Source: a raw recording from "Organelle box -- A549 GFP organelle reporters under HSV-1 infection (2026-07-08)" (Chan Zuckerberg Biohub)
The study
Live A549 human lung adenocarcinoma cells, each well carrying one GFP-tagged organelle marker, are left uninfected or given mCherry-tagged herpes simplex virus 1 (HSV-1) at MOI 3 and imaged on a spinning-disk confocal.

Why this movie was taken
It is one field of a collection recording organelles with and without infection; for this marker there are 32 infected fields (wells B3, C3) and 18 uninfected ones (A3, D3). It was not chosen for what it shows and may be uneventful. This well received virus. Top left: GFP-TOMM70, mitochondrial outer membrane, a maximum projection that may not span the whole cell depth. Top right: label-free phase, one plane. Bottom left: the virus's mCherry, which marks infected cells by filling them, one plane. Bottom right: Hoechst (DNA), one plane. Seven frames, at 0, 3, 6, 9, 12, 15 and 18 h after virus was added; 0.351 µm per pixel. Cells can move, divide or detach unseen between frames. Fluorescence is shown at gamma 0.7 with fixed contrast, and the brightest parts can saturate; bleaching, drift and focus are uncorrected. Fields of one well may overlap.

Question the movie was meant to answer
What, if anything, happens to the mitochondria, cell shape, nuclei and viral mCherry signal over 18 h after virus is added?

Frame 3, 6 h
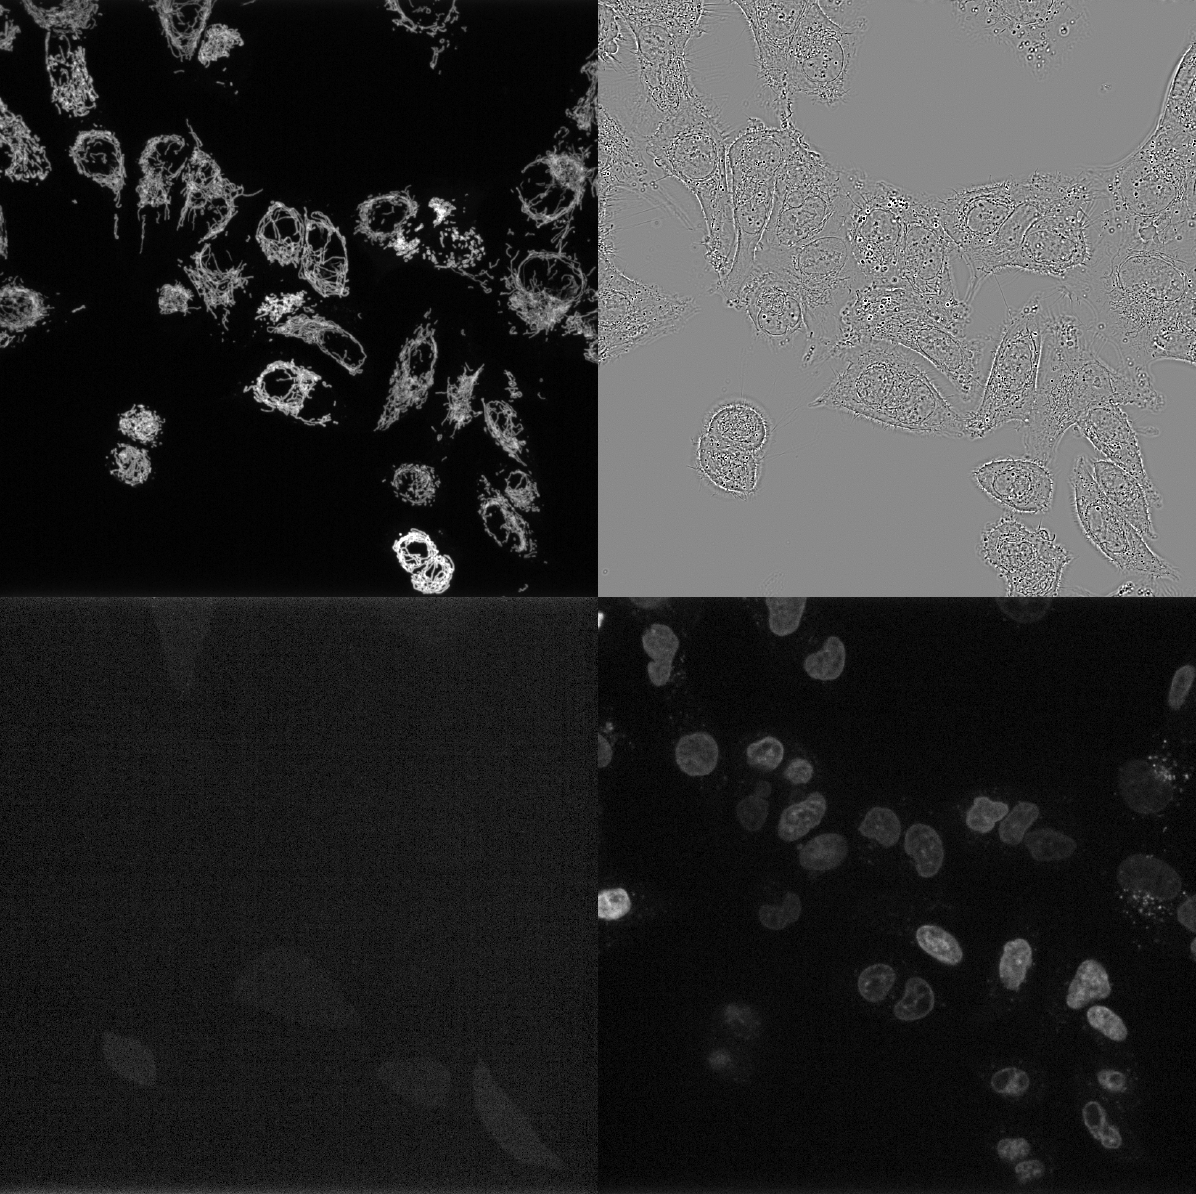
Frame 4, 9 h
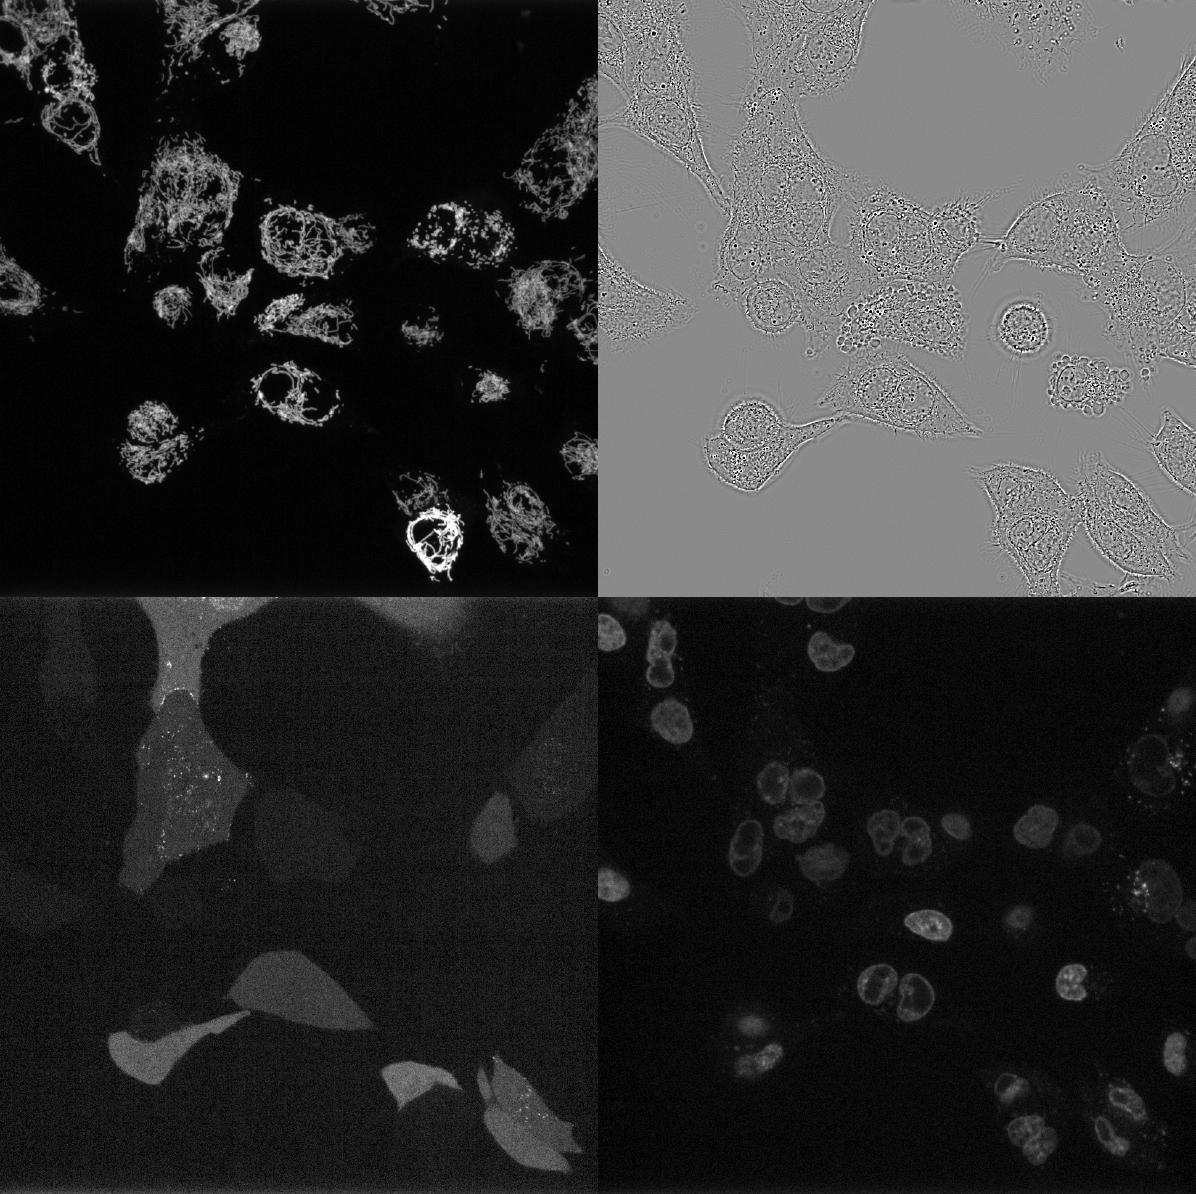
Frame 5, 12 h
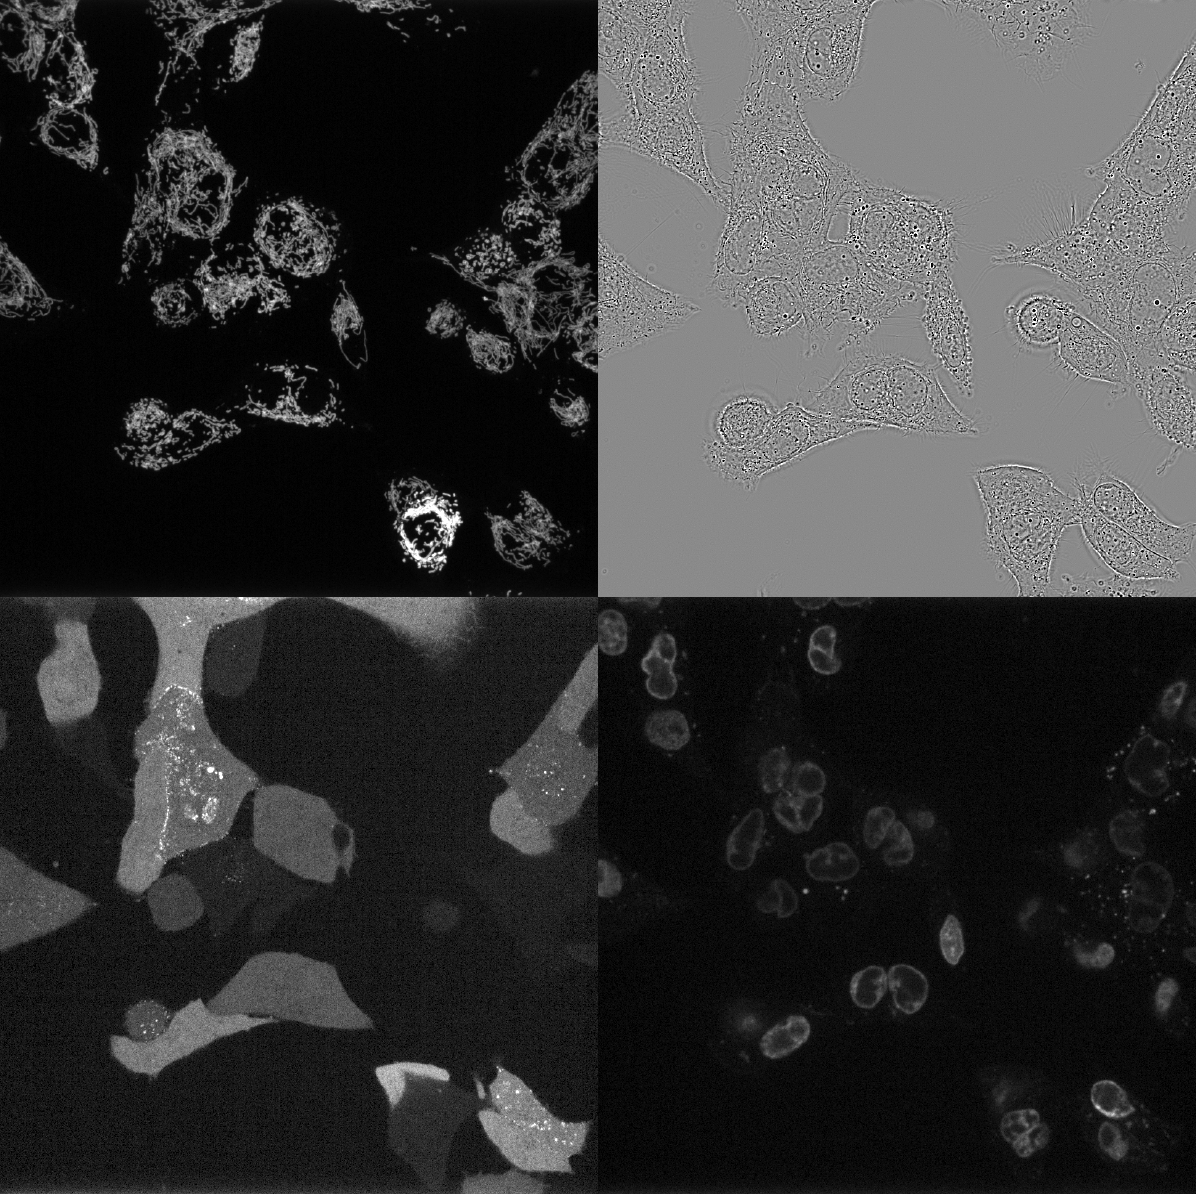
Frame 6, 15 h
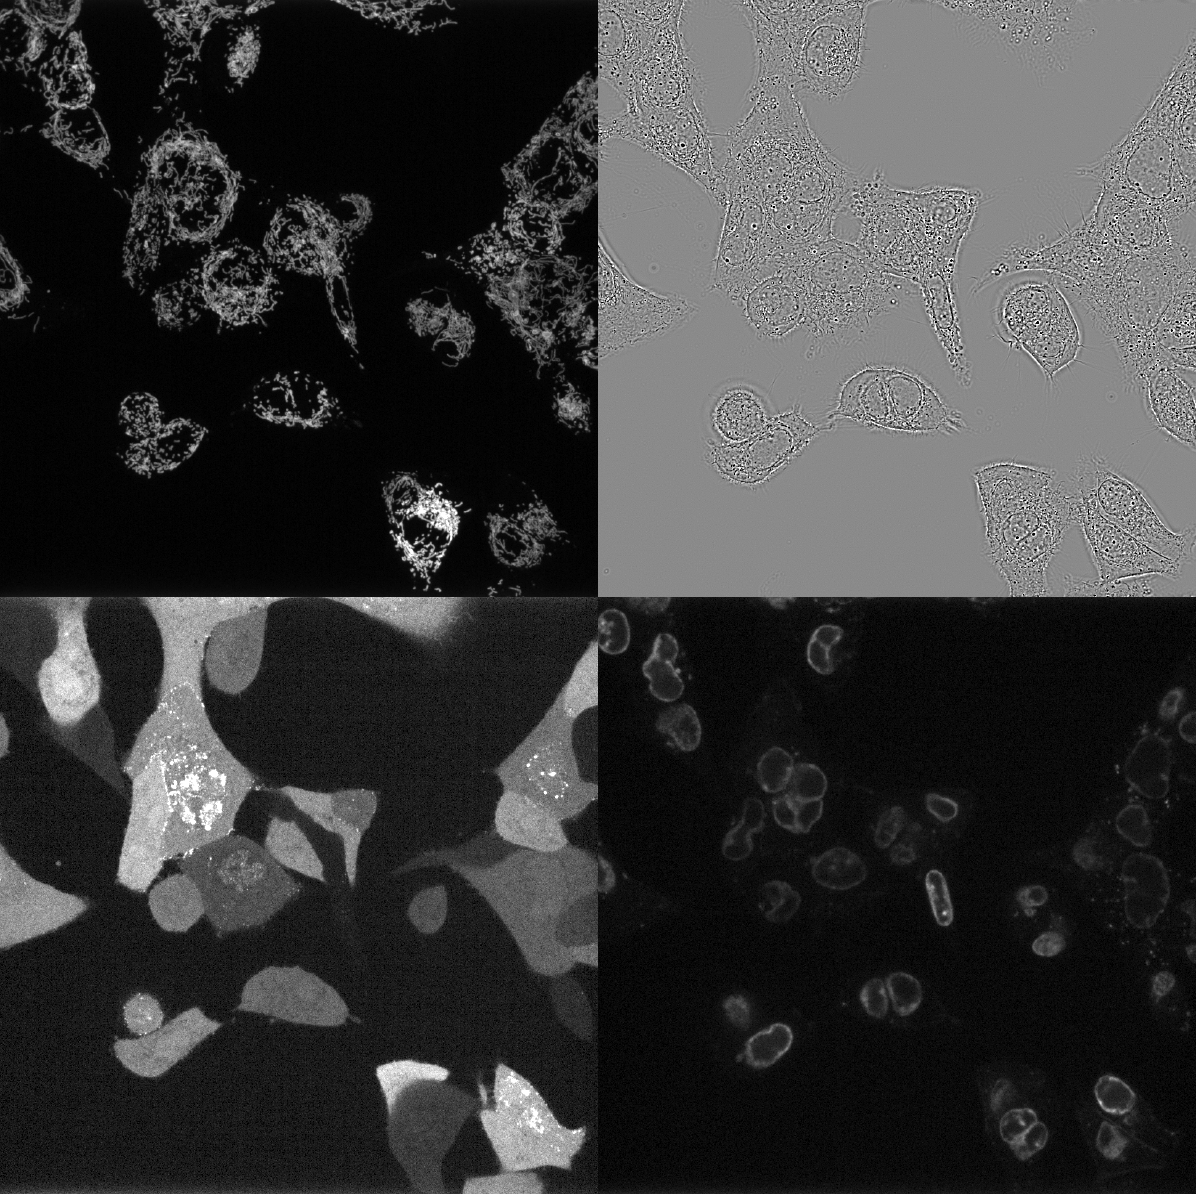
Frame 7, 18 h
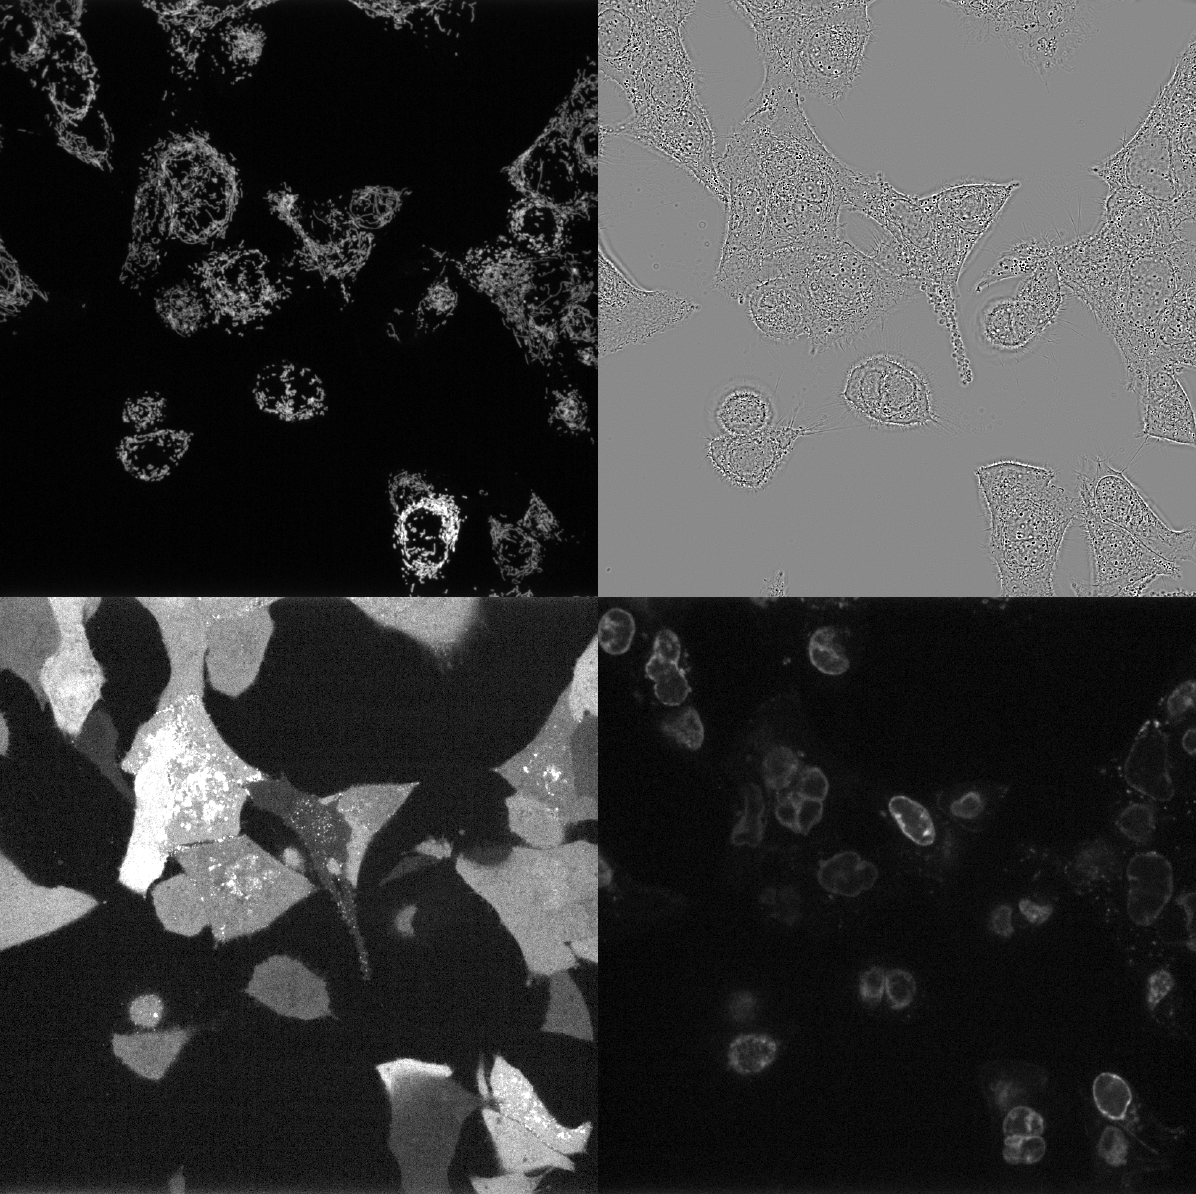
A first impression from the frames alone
Reporter puncta do not track diffuse mCherry level. Seen: the clustered-nuclei cell, the spindle cell and the small round cell carry mCherry puncta at modest diffuse signal. The binucleate cell never shows clear puncta, and the strap-like cell becomes the brightest without comparable puncta. The small round cell is punctate beside a smoother partner that was brighter at 9-12 h. Known: protein aggregation generally rises with concentration. Inference: a simple concentration-driven aggregate of the reporter is therefore less likely. A cell state, such as the stage of viral assembly, secretory or endosomal capacity, or uptake of labelled material from neighbours, could decide who forms puncta. Saturation and the single plane could hide puncta in the brightest cell.

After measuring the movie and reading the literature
Red viral spots depend weakly on cell brightness
In herpes-infected lung cells, the red virus reporter gathers into bright spots in some cells but stays smooth in others that are equally bright or brighter; spots are only slightly commoner in brighter cells, and what decides which cells form them is unknown.

Three things could not be tested: where the puncta sit, which viral gene carries mCherry, and whether puncta lie outside the single plane. Two tests of possible causes came out null: contact with a brighter neighbour and time since red signal appeared. The cause is therefore open.

What is seen is that some HSV-1-infected A549 cells form bright red spots while others of equal or greater red level stay smooth. In the main movie at 12 h, unsaturated, the clustered-nuclei cell and the strap-like cell beside it have similar levels (274 and 313 on a 0-1000 scale), but strongest spot responses of 121 and 15. The strap-like cell is still smooth at 602 at 15 h. The binucleate cell never forms clear spots. The small round cell is punctate at 174 while its partner at 313 is nearly smooth. The reader was wrong that the clustered cell stays modest: it reaches 737, partly saturated.

Over four infected fields from two wells, with noise equalised, 26 of 86 smooth regions at 15 h are brighter than the median of 19 punctate ones. Inspecting 20 bright spot-free regions, about 16 are genuine smooth cells; about 15 of the 19 punctate regions are genuine. All four infected fields show both kinds; the one uninfected field opened has almost no red spots.

Against the title's 'do not track', spot density rises weakly with level (rho 0.21-0.30), and at 9 h level predicts the few punctate cells well (AUC 0.81-0.98, 3-7 cells). Detection was even for strong spots (recall 0.93-0.95), but weak spots were mostly missed, so 'smooth' means no strong spot in this plane. The images are a single plane, not a projection or average; gamma was inverted and saturated cells removed.

A single shared concentration threshold does not fit. Some cell property beyond level probably contributes (about 0.6). Punctate status persists: 18 of 26 punctate against 20 of 112 smooth regions were punctate three hours later, and each transition taken alone agrees. Persistence could also reflect lasting deposits, a cell-specific aggregation threshold, or repeated segmentation errors.

Spots lie near nuclei and along cell borders. This recalls envelopment and egress sites (PMC7948757; PMC11406995), but mCherry also lasts in lysosomes (PMC3931630). The record has no paper and does not mention puncta. What remains new beyond PMC7948757 is a per-cell comparison of puncta with diffuse reporter, a modest addition.

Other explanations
1. Concentration-driven aggregation. Shared threshold: excluded within detection limits, about 0.1. Cell-specific threshold or slow nucleation: not tested, fits weak positive rho and persistence, about 0.25.
2. Uptake from brighter neighbours. For: border puncta; a few spots in pixels at background at 9 h (8 in C_3_10, 3 in B_3_13, 2 in main, 0 in C_3_14). Against: brighter-neighbour contact does not clearly predict puncta (punctate 6/56 v 3/48, 10/75 v 4/49, 11/75 v 2/48 at 12, 15, 18 h; p 0.50, 0.56, 0.08). That direction is uniformly towards uptake, and the detector used there was less sensitive. About 0.15 as main driver.
3. Infection age. Proxy came out null. About 0.1, not excluded because gene-specific stage was not measured.
4. Single plane, saturation, or detection limit. mCherry is one plane, not a projection, so puncta out of focus are missed and rounded cells are sampled elsewhere; weak spots are missed. Neighbouring flat cells differ across frames while unsaturated. About 0.15 for making much of the pattern.
5. Autofluorescence or bleed-through. Near absent at 0-6 h and in the uninfected field; no consistent coincidence with Hoechst or GFP spots, though Hoechst z=4.0 in one of ten field-frames (B_3_13, 12 h). Under 0.03.

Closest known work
Nearest opened: PMC7948757 (passages). eYFP-ICP0/gC-mCherry HSV-1 shows red juxtanuclear then scattered compartments, with cells at one time point in different stages. Same: late red puncta and cell-to-cell staging. Differs: known envelope-protein tag, HFF cells; the passages read do not compare puncta with diffuse level. What is left as new is only that comparison, for an unspecified reporter in A549 cells.
PMC11406995 (passages): particles accumulate at juxtanuclear Golgi, cell extensions and junctions. Same: spot positions. Differs: capsid and glycoprotein tags, no diffuse pool.
PMC3931630 (passages): mCherry persists and is released in lysosomes; cites Katayama 2008 on lysosomal accumulation of GFP-like proteins (title only seen). Same: ordinary route to red puncta. Differs: lysosomal fusions, no virus.
PMC6570482 (passages): ICP4 changes from diffuse to foci with stage, level rising with stage; large cell variability.
PMC12153267 (passages): heterogeneous late-protein expression with a threshold for progeny; puncta not analysed in the passages read.
PMC10374626 (not opened, abstract only): cell state predicts HSV-1 heterogeneity.

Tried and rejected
Two earlier detectors were dropped for the correlation. The absolute threshold gave rho 0.17-0.18 per frame at 60 and about zero overall at 100 (0.02). The noise-scaled threshold gave rho 0.25, -0.14, -0.09, -0.33, but recall of fixed-amplitude spots fell from 0.54 to 0.00 with brightness, so its negative values are unsafe. The noise-equalised version is used; its noise draw changes counts slightly (punctate 17, 19, 24; 14, 19, 26). Null or inconsistent: neighbour brightness, time since onset, coincidence with Hoechst/GFP spots and distance to the nucleus. About a fifth of inspected regions were segmentation pieces.

